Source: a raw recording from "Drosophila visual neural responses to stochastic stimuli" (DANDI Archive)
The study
The authors image neurons of the motion-detection circuit in the optic lobe of living flies viewing visual stimuli. They alter ion channel expression in single cell types to ask how the timing of inputs to the direction-selective T4 and T5 cells relates to the speed tuning of motion detection.

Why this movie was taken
It is one of many recordings, collected to compare calcium responses in manipulated and control flies; it was not chosen for what it shows. This female fly carries RNAi against the calcium channel cacophony in Tm3, an excitatory input to T4. Tm3 axons express GCaMP6f (brighter when calcium rises), imaged by two-photon at 930 nm. One grey panel shows fluorescence. The stimulus during the clip is not stored; horizontal stripes or uniform flicker are probably stray stimulus light. The clip runs 0 to 59.69 s, 195 frames about 0.31 s apart, each averaging 4 raw frames (7965-8744 of 11577; 13 Hz assumed), so faster changes are blurred. Frames appear already motion-corrected, so jumps or black margins can occur; smoothing 1 px, fixed contrast, no bleaching correction. Scale not recorded; orientation may be rotated or mirrored.

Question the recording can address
Does fluorescence in these Tm3 axons change over the minute, and if so where and when?

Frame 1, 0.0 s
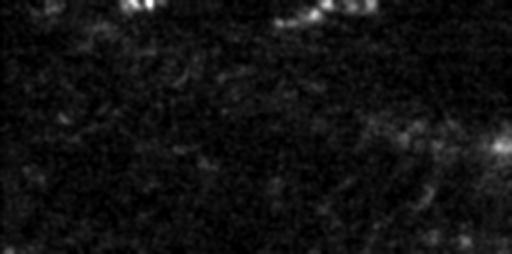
Tm3 neurons carry brightness-increase (ON) signals through the fly's optic lobe. Each runs through the layered medulla and sends its axon on to the lobula. From other work, the lamina neuron L1 inhibits Tm3 with glutamate; when light rises, L1 hyperpolarizes, and Tm3 is released from inhibition and depolarizes. Voltage-gated channels then admit calcium at its terminals, driving acetylcholine release onto T4 dendrites in medulla layer 10. Cacophony, the fly's Cav2 channel, is a main route for that presynaptic calcium, so its knockdown might shrink or reshape the axonal signal and alter when T4 receives excitation. RNAi rarely removes a channel completely, and other calcium channels may compensate.

At the start, most of the imaged neuropil is dim, consistent with low calcium, since GCaMP6f glows weakly without it. Faint clumps form a loose band that probably contains Tm3 terminals or varicosities, with one much brighter patch at the band's end. A beaded strand and compact spots along one margin are the brightest structures. Those could be active axons, strongly expressing processes or autofluorescent tissue; one frame cannot separate high calcium from abundant indicator. Only changes over time, against this baseline, can show activity.

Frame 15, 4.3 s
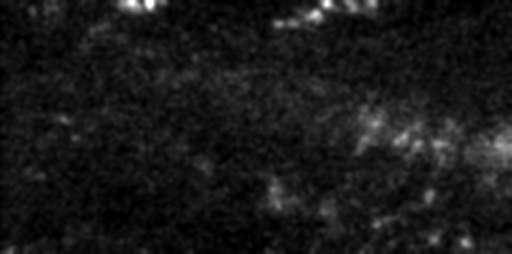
Calcium is now probably rising in a group of neighbouring Tm3 terminals. Until about 3 s the band only flickers near its starting level while faint stripes, probably stray stimulus light, cross the field. The stripes vanish at about 3.1 s; the band's clumps brighten by 3.4 s, sag briefly at 4.0 s, then reach about two and a half times their starting signal at 4.3 s, with the strongest gain at the end that was initially dim. The patch at the opposite end gains nearly as much light on a brighter base. A separate clump and several small spots deeper in the field brighten too, so the response spans several sites, perhaps Tm3 arbors of adjacent columns sharing a visual input such as local brightening.

The beaded strand and compact spots along the margin also brighten, by roughly a fifth, so they are not an inert reference and may be Tm3 processes whose calcium changes less or more slowly. Neuropil farther along the field, away from these sites, barely changes, which argues against a general gain change. A slight focal shift remains possible. If this is calcium, the knockdown has not abolished entry: residual Cacophony or other channels could carry it. Without the stimulus record or a control, neither its trigger nor any weakening can be judged.

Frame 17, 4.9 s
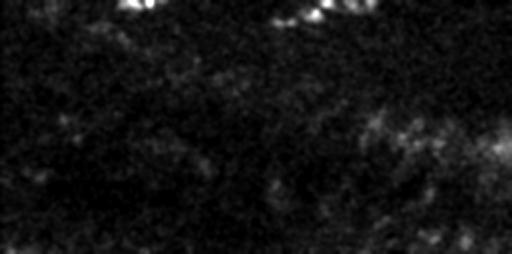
Calcium is probably falling again in the Tm3 terminals that had just brightened, though not to rest. The end of the band that gained most is already dimmer by 4.6 s and fades further by 4.9 s, when the band as a whole still holds well above its starting level; the separate deeper clump loses most of its gain. The patch at the far end keeps much of its brightness, so its resting calcium or indicator content is probably higher. Once calcium entry slows, membrane pumps, exchangers and internal stores clear it; in other neurons GCaMP6f decays over a few hundred milliseconds, compatible with this drop.

The diffuse background darkens in the same frames. If that background is stray stimulus light, the screen may have dimmed, which would return inhibition to an ON cell such as Tm3; the stimulus itself is unknown. Lost stray light explains only a small part of the drop, because the terminals lose far more than their surroundings. The marginal strand goes on brightening while the terminals fall, so a loss of gain or a large focal shift is unlikely, and the strand follows a slower time course. A single rise and fall cannot show whether the knockdown altered clearance or timing.

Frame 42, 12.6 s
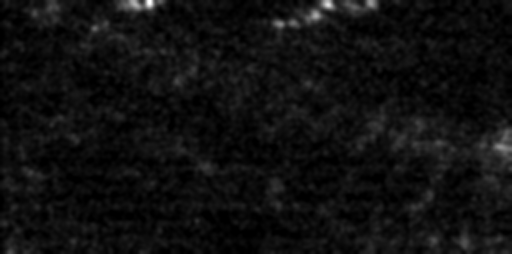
The Tm3 terminals keep responding for several seconds before they go quiet. The band partly rebounds at 5.2 s, declines unevenly, and at 8.0 s the separate deeper clump brightens almost to its first peak for about one frame, with the deeper row and deeper varicosity joining and the band rising only modestly. This repeated brightening within one episode suggests a fluctuating drive, perhaps local brightenings reaching different columns at different moments.

Stripes return at about 8.3–8.6 s, and the terminals then sink to their starting level by about 9.5 s and stay there through 12.6 s, with the far patch still the brightest part. Probably the stimulus has changed and tonic entry has stopped, through renewed inhibition of Tm3. The last step takes roughly a second, somewhat longer than GCaMP6f needs to report clearance after a brief event, so entry probably tapers.

The marginal strand and the lowest compact spots dim over the same seconds, back to about where they began. Since they had brightened with the terminals, this is a return to rest, not bleaching, and suggests they share the response with slower kinetics, though focal drift could add to it. The knockdown's role cannot be judged.

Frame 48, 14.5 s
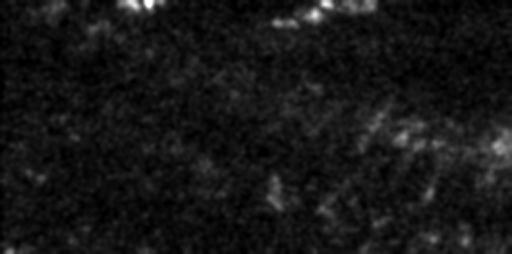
Calcium probably rises again in several Tm3 terminals, and not all at once. The separate deeper clump brightens first, at 13.2 s, while the band is still dim; the band and deeper row follow at 13.5 s. Both weaken by 14.2 s and strengthen again at 14.5 s. This staggered rise is hard to explain by a single gain change, and could reflect columns receiving light at different moments, though 0.3 s sampling makes the order uncertain.

The stripes disappear as this rise begins, as they did just before the first one, which hints that both follow a change in the visual stimulus. The dip at 14.2 s coincides with a dark background, as did the fall at 4.9 s, again as expected if stray stimulus light and an ON cell's drive dim together.

Thin oblique processes become clearer near the band and below it by 14.5 s, probably neurites whose calcium has risen. The marginal strand and its compact spots jump by about a third at 13.5 s, as they rose with the first episode. They probably respond too, although a repeated small focal movement could contribute. If the terminal signal is calcium, these knockdown axons can respond repeatedly, but their strength relative to controls remains unknown.

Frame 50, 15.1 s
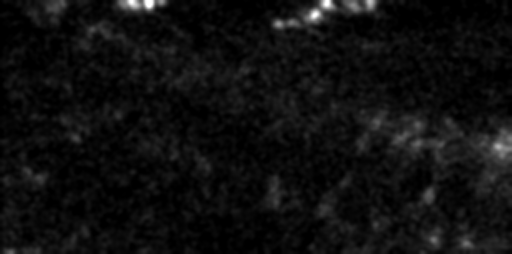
Calcium probably peaks in the Tm3 band at 14.8 s and is already falling by 15.1 s. The oblique process at the band's initially dim end gains most, then loses most. It brightens in place along with the neighbouring clumps, which makes it more likely to be an active Tm3 neurite than one merely drifting into focus. The far patch swells and shrinks with the band but stays brightest.

The separate deeper clump has already levelled off by 14.5–14.8 s while the band still rises, and both drop together at 15.1 s. Its lead near 13.2 s is therefore not clearly repeated, so columns driven at different times remain only a possibility.

The marginal strand and two compact deep spots hold fairly steady, which argues against a large focal shift. The diffuse background falls at 15.1 s to about half its previous level, probably because the stimulus darkens; the terminals lose several times more than the background does, so their drop is mostly their own. A brief dark moment that lets inhibition return to Tm3 would stop entry and let calcium be cleared within about 0.3 s; whether the knockdown shapes this needs controls.

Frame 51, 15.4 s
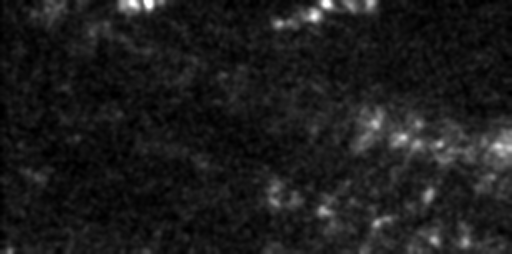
Calcium probably surges again in the Tm3 terminals, now in two groups at once. Within one frame the band's clumps brighten well beyond their 15.1 s level, with compact spots standing out from fainter processes, as expected if varicosities concentrate calcium entry. A second, deeper row of small spots also lights up and more than doubles, including a hooked process barely visible before; these may be terminals in another layer or neighbouring columns. The separate deeper clump rises in the same frame.

The background, dark at 15.1 s, is now nearly three times brighter, probably because the stimulus has brightened. Stray light alone cannot make the surge, since the terminals gain much more than the background and neuropil farther along the field does not join in; the marginal strand also barely changes, so a uniform gain change is excluded. Terminals that dim and brighten with stray stimulus light behave as an ON neuron should. Some terminals change shape as well as brightness, so a small local focal shift may contribute.

The fall at 15.1 s, which I read as entry stopping and calcium clearing, now looks more like a brief dip within a longer active episode.

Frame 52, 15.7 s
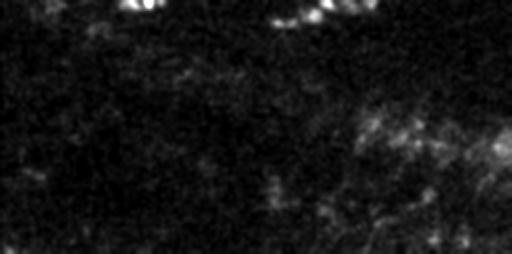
Calcium is probably beginning to fall in many of the Tm3 terminals that surged one frame earlier, but unevenly. The band's brightest varicosities lose their sharp peaks, yet the band as a whole keeps about four fifths of its gain over rest. The deeper row loses more, and the separate deeper clump dims too, mostly on one side. Two small varicosities within the band hold their signal or brighten slightly. The background darkens in the same frame, so a dimmer stimulus could again be reducing Tm3's drive.

Tissue movement may add to this. The hooked process dims at its brightest point yet now appears as a longer, thin neurite reaching toward a neighbouring spot, and the band's end clump rearranges into an elongated strand. Falling calcium alone would not reveal new stretches of neurite; a slight focal shift could, although so could noise, since the neurite is barely brighter than its surroundings. The marginal strand stays bright, so any shift is small or local. Because most of the band's signal outlasts the single frame at 15.4 s, that surge is unlikely to be only movement.

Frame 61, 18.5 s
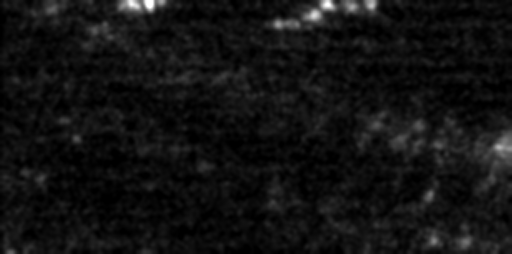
Calcium stays raised in the Tm3 band for about two more seconds, then probably drops quickly. The band loses its sharpest peaks by 16.3 s but holds a plateau, well above rest, until 18.2 s; within one frame, at 18.5 s, it loses much of this, leaving a faint group. The separate deeper clump fluctuates more, fading by 16.3 s and recovering before it too is nearly lost at 18.5 s. A plateau lasting seconds means continued or repeated entry, since GCaMP6f would otherwise have decayed.

Stripes return at 18.5 s, in the frame where the terminals fall. With the similar order near 8.6 s, this suggests that the stimulus changes phase and inhibition of Tm3 resumes, ending an active episode of about five seconds. Adaptation may explain the lower plateau, but the abrupt end looks imposed by the stimulus.

The deeper compact varicosity, two spots below it and the far patch remain visible. The marginal strand climbs to its brightest near 17.8 s and dims at 18.5 s, so it shares the episode with a slower rise, and neither bleaching nor a large focal shift is needed. The thin neurite beside the deeper varicosity flickers near the limit of visibility and says little.

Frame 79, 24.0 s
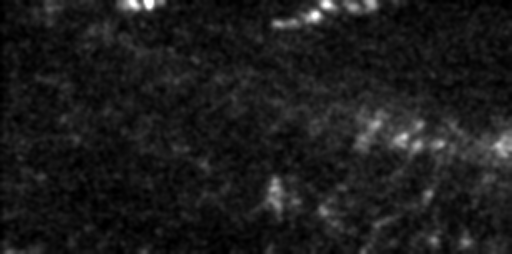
Calcium probably rises again in the Tm3 terminals after several quiet seconds. The band stays faint from 18.8 to 23.4 s, with only flicker, then brightens at 23.7 s and more sharply by 24.0 s. The separate deeper clump and the small spots beside it light up in the same interval, the clump to its highest level so far. The far patch gains about as much light as at earlier rises, which looks small only because its base is brighter. The marginal strand, which had sunk during the quiet seconds, recovers by about a third, while the lowest two spots change little. Neuropil farther along the field stays level, so a general gain change is unlikely.

This is the third clear rise, each about ten seconds after the last, and it recruits largely the same sites. Such recurrence suggests a shared, repeated visual drive that releases Tm3 from inhibition, although movement could also repeat. The stripes vanish at about 23.4 s, just before the terminals brighten, as they did before both earlier rises, and the background lifts by 24.0 s, which fits a changed stimulus. The axons still respond despite the cacophony knockdown.

The oblique deep neurite reappears with this rise, so my 15.7 s reading of it as partly a focal shift now looks less secure.

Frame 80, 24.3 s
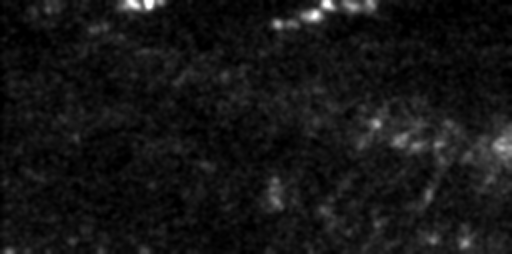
Calcium is probably already falling in the Tm3 terminals, about one frame after their third rise. The end of the band that was dim at the start loses most of its diffuse, oblique signal, but one compact varicosity within it stays bright. The neighbouring varicosities fade less. The separate deeper clump and the small spots beside it also dim, as in the first fall, so the sites that rise together largely decline together.

The deep oblique neurite almost vanishes in the same frame. Having come and gone with the terminals, it is more likely to carry calcium than merely to drift through focus. Thin neurites may also clear calcium faster than varicosities, given their larger surface for their volume. Still, the deeper varicosity now looks elongated, so slight movement probably contributes.

The marginal strand, far patch and two lowest spots hold, arguing against a general gain change, although the background darkens. As at 15.1 s, this could be only a brief dip.

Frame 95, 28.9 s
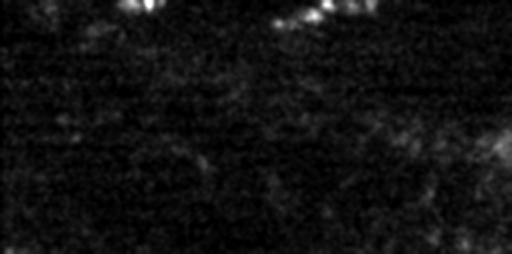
Calcium in the Tm3 terminals probably rises once more and then subsides over about three seconds. The band is dimmer at 25.2 s, but by 25.8 s its varicosities, the separate deeper clump and the small spots near it brighten together. The fall at 24.3 s was therefore probably a dip within a longer episode, as suspected. By 26.5 s these sites weaken, and by 28.9 s the clump is nearly lost and the band is faint, while the marginal strand changes little.

Stripes return as the terminals go quiet, as near 8.6 and 18.5 s. Rises and stripes each recur about every ten seconds, out of step, which favours a repeating stimulus that alternately releases and inhibits Tm3, though its identity remains a guess.

The deeper varicosity stays bright until 28.3 s, with a thin process beside it, and dims only by 28.9 s. That weakens my claim that this neurite follows the terminals' calcium; slower local clearance or slight movement could explain it.

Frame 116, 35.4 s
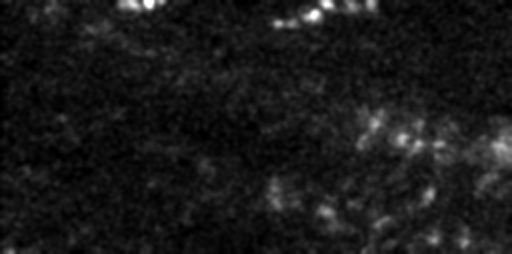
Calcium probably surges again in the Tm3 terminals after a quiet spell, the fourth such episode at roughly ten-second spacing. The band fades almost completely by 32.0 s and regains a few faint varicosities at 33.2 s. At 33.5 s the band, the separate deeper clump and part of the deeper row brighten together; they dip at 34.2 and 35.1 s and peak at 35.4 s, when compact varicosities and the hooked process stand out. Calcium channels clustered at release sites would concentrate entry there. The dip at 34.2 s and the peak at 35.4 s coincide with a dark and a bright background, so a flickering stimulus probably sets these fluctuations.

The marginal strand also falls by about a third during the quiet spell and recovers with the terminals, as does the far patch, so both share the rhythm. Neuropil elsewhere does not, which argues against a general gain change. The stripes fade as the terminals recover, again fitting a repeating stimulus that alternately inhibits and releases Tm3. The band's peak matches those of the earlier episodes, so the knockdown axons show no obvious loss of response with repetition.

The deeper varicosity remains visible at 32.0 s, so the slow local clearance I suggested at 28.9 s is less likely than higher resting calcium or more indicator; it still brightens with this surge.

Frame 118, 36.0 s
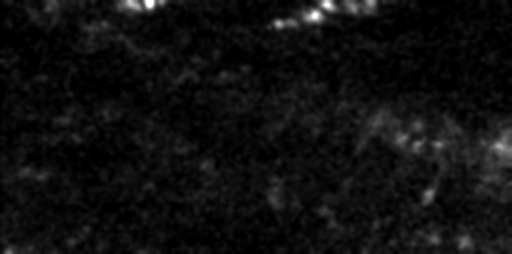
Calcium is probably falling in the Tm3 terminals, over about two frames and unevenly between sites. The end of the band that was dim at the start changes most: its sharp varicosities soften by 35.7 s and leave only a diffuse oblique streak by 36.0 s. The deeper row, including the hooked process, weakens in step and nearly disappears, and the separate deeper clump fades too. Three neighbouring varicosities in the band dim less, perhaps because they hold more indicator or clear calcium more slowly. This pace fits reduced entry followed by clearance, but as before it could be a dip within a longer episode.

The background darkens to well below its usual level in these two frames, as at 15.1 s, so the stimulus has probably dimmed and briefly returned Tm3 to inhibition. The marginal strand stays bright, so a general gain change is unlikely. The deeper varicosity persists, and at 36.0 s a thin neurite can be traced from it toward the band, perhaps linking varicosities of one axon. The neurite is no brighter than usual here; it is easier to see because the terminals around it have dimmed, so it is not evidence of movement.

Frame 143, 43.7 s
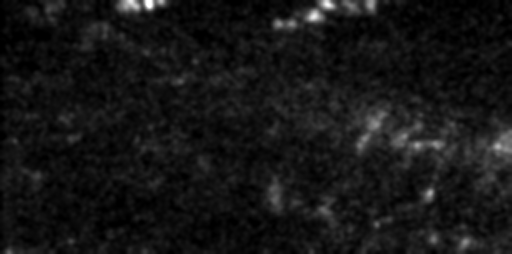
Calcium in the Tm3 terminals probably subsides over several seconds, then rises again in a fifth episode, keeping the roughly ten-second rhythm. The band partly recovers at 37.2 s and again at 38.2 s, so the fall I described at 36.0 s was probably another dip within a longer episode. After about 38.5 s its varicosities fade to near background by 41.2 s, slower than GCaMP6f decay alone would predict, so entry probably tapers. They stay faint until 43.1 s and brighten abruptly at 43.4 s, together with the separate deeper clump and the deeper row, and the band rises further by 43.7 s. The oblique neurite at the initially dim end gains most, again.

Stripes accompany the decline from 38.5 s and are gone when the terminals recover, strengthening the link to a repeating stimulus, perhaps alternating inhibition and release of Tm3. The deeper varicosity outlasts the band but dims at 42.5 s. The marginal strand also fades, by about a third between 38.8 and 43.1 s, and begins to recover at 43.7 s, after the terminals. This lag, seen at earlier rises too, suggests slower calcium handling there, though focus may contribute. The knockdown axons still respond; how strongly relative to controls remains unknown.

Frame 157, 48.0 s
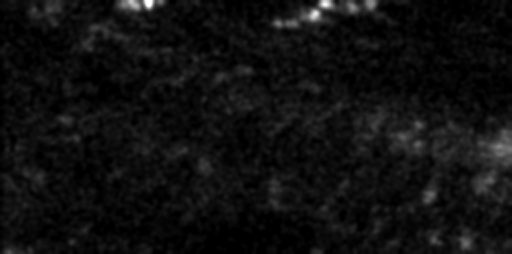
Calcium in the Tm3 terminals probably falls from its fifth peak to a lasting plateau. The largest loss comes within 0.6 s: by 44.3 s the band's oblique neurite, the separate deeper clump and the deeper row have all weakened. The band's varicosities then hold a lower, fluctuating signal, with shared recoveries at 46.2 s and 47.4–47.7 s, until a drop at 48.0 s leaves only a faint group. An early peak followed by weaker, lasting entry would fit partial adaptation, though a fluctuating stimulus could do the same. The drop at 48.0 s comes without obvious stripes but in a dark spell of the background from about 47.1 s, so it may be another response to dimming.

The deeper varicosity also dims at 45.8 and 48.0 s and recovers between, so its signal is not only steady resting calcium or indicator. A thin process beside the deeper row returns at 47.4 s, with the shared recovery, as it would if it carries calcium. The marginal strand climbs to a peak near 46.5 s and eases by 48.0 s, and the far patch stays high, so bleaching is unlikely.

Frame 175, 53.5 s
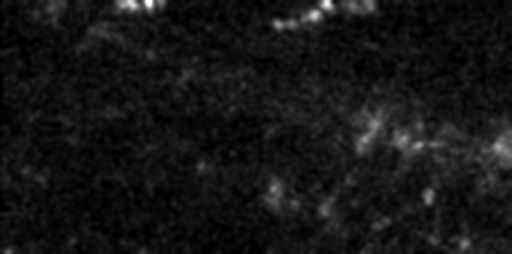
Calcium in the Tm3 terminals rebounds once more, goes quiet, and probably rises for a sixth time. At 48.3 s the band, the separate deeper clump and the deeper row brighten together almost to their level at the fifth rise, so the low signal at 48.0 s was a dip. They fade within about a second as stripes return at 48.6 s. The varicosities stay faint from about 49.5 to 53.2 s, then brighten sharply at 53.5 s together with the clump and the deeper row. The initially dim end again gains most in proportion, so largely the same axon sites are recruited each time, about ten seconds apart.

Stripes accompany the quiet phase and are gone at about the time the terminals recover. This fits renewed visual drive, perhaps release from inhibition, although the stimulus remains unknown. The marginal strand loses about a third of its signal in the quiet phase and has only begun to recover at 53.5 s. Neuropil elsewhere stays level, which argues against a general gain change.

The deeper varicosity peaks with the others at 48.3 s, fades more slowly to a low but visible level, and rebounds with them, so higher resting calcium or indicator, which I favoured at 35.4 s, cannot alone explain its persistence; slow local clearance may contribute. Its thin neurite is clearest at 48.3 s and fades after the band, which fits calcium at least as well as movement. Responses persist despite the knockdown.

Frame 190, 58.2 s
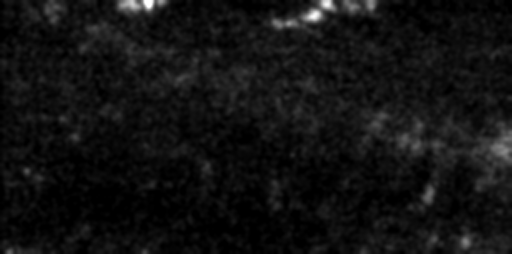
Calcium in the Tm3 terminals probably fluctuates through a sixth active episode. The band, deeper row and clump drop by 53.8 s, one frame after their rise, but the band returns to an even higher peak at 54.8 s, with sharp varicosities and a clear thin neurite leading from the deeper varicosity. From 55.1 s the band declines slowly and unevenly, dipping at 56.6 s and partly recovering at 56.9 s, and at 58.2 s it still holds somewhat above rest; the clump and deeper row have by then sunk to rest. In other work Tm3 calcium responds transiently to a 5 s flash (PMC6845231), so the slow decline could be adaptation, while the repeated peaks suggest a stimulus that brightens several times. Without controls the knockdown's share is unknown.

The marginal strand climbs over the first second or so and then holds a plateau to 58.2 s, while the far patch follows the band's peaks. Their raised signal argues against bleaching, and level neuropil elsewhere argues against a general gain change. The deeper varicosity also stays high for about three seconds after the band begins to decline, so its calcium is probably cleared more slowly or driven for longer.

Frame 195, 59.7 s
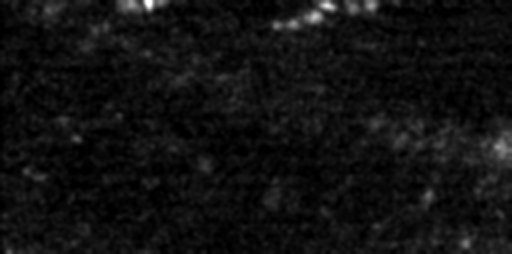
Calcium in the Tm3 terminals probably returns to rest in this last second and a half. The band loses most of its remaining signal between 58.2 and 58.5 s, and its varicosities then only flicker and merge with the background by 59.7 s; the separate deeper clump shows no rise. Faint stripes reappear at 58.5 s, in the frame of that drop, as at 18.5 s, which again suggests a repeating stimulus, with Tm3 probably held down by inhibition in this phase. The marginal strand begins to dim too, as in earlier quiet phases, to about the level it had at the start of the movie, so bleaching over the minute is slight.

The deeper varicosity stays visible but fades, with a thin neurite traceable at 58.8–59.1 s while the band is silent; so faint a process may only be flickering in noise or shifting slightly.

Over the minute, largely the same axon sites brightened in six episodes of about five seconds, beginning about ten seconds apart. If these are calcium responses, cacophony knockdown leaves enough entry, through residual or other channels, to support them. Whether it changes their size or timing needs the stimulus record and matched control flies.

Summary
Tm3 neurons carry ON signals to T4. From other work, rising light hyperpolarizes L1 and releases Tm3 from glutamatergic inhibition, with GABA receptors also contributing (PMC6845231); calcium then enters its terminals, partly through Cacophony, and drives acetylcholine release. In these knockdown axons, a band of varicosities, a separate deeper clump and a deeper row brightened together in six episodes, about 3.4–9, 13–18.5, 23.7–28.6, 33.5–39, 43.4–49 and 53.5–58.5 s, and were faint between them. Each probably reports calcium entry. Stripes left as each episode began and returned near its end, so a stimulus alternating about every five seconds probably releases and inhibits Tm3. Within episodes the terminals rose and fell repeatedly, tending to brighten and dim with the stray-light background, as an ON cell following a flickering stimulus would. The marginal strand and far patch joined every episode, by about a quarter on average, the strand more slowly. Responses persisted, so the remaining channels probably admit enough calcium.

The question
Yes, fluorescence changes, repeatedly and locally. The band averaged about 60% brighter in episodes than between them, its initially dim end about 80% and the clump about 70%, while neuropil farther along the field did not change, which excludes a general gain change. These sites are bright at 24.0 and 43.7 s but weak at 0.0 and 59.7 s; 15.1 s catches a dip within an episode. Peaks did not shrink over the minute, so bleaching was slight. Two control flies and another knockdown fly recorded in the same dataset show a similar alternation of about ten seconds, so the rhythm most likely comes from the stimulus and not from the knockdown or this animal's movement. That the changes are calcium is likely, not proven, because small focal shifts are possible and no calcium-independent marker was recorded. Onset order within 0.3 s is uncertain, and without the stimulus record and matched controls the movie cannot show any effect of the knockdown.

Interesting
First, the band's initially dim end changes most in proportion, whereas the far patch gains a similar amount of light on a much brighter base. Its axons may hold high resting calcium, contain more indicator or overlap unresponsive processes. I am fairly sure of the difference, not its cause. Receptive-field mapping with a co-expressed red marker would separate these.

Second, the terminals' brief peaks and dips within an episode tended to match brightening and darkening of the background, while distant neuropil showed no such match. This suggests Tm3 calcium following a changing stimulus within a frame. I am moderately sure; out-of-focus light could add to it. Recording the stimulus trace would test it and give the response delay that the knockdown might alter.

Third, the deeper varicosity and the marginal strand stay bright later into each episode than the band, and the strand rises about one frame later. They could clear calcium more slowly, or belong to another part of the Tm3 arbor; slow focal movement is an alternative. Confidence is moderate for the timing, low for the cause. Fast volumetric imaging of single labelled Tm3 axons would decide.

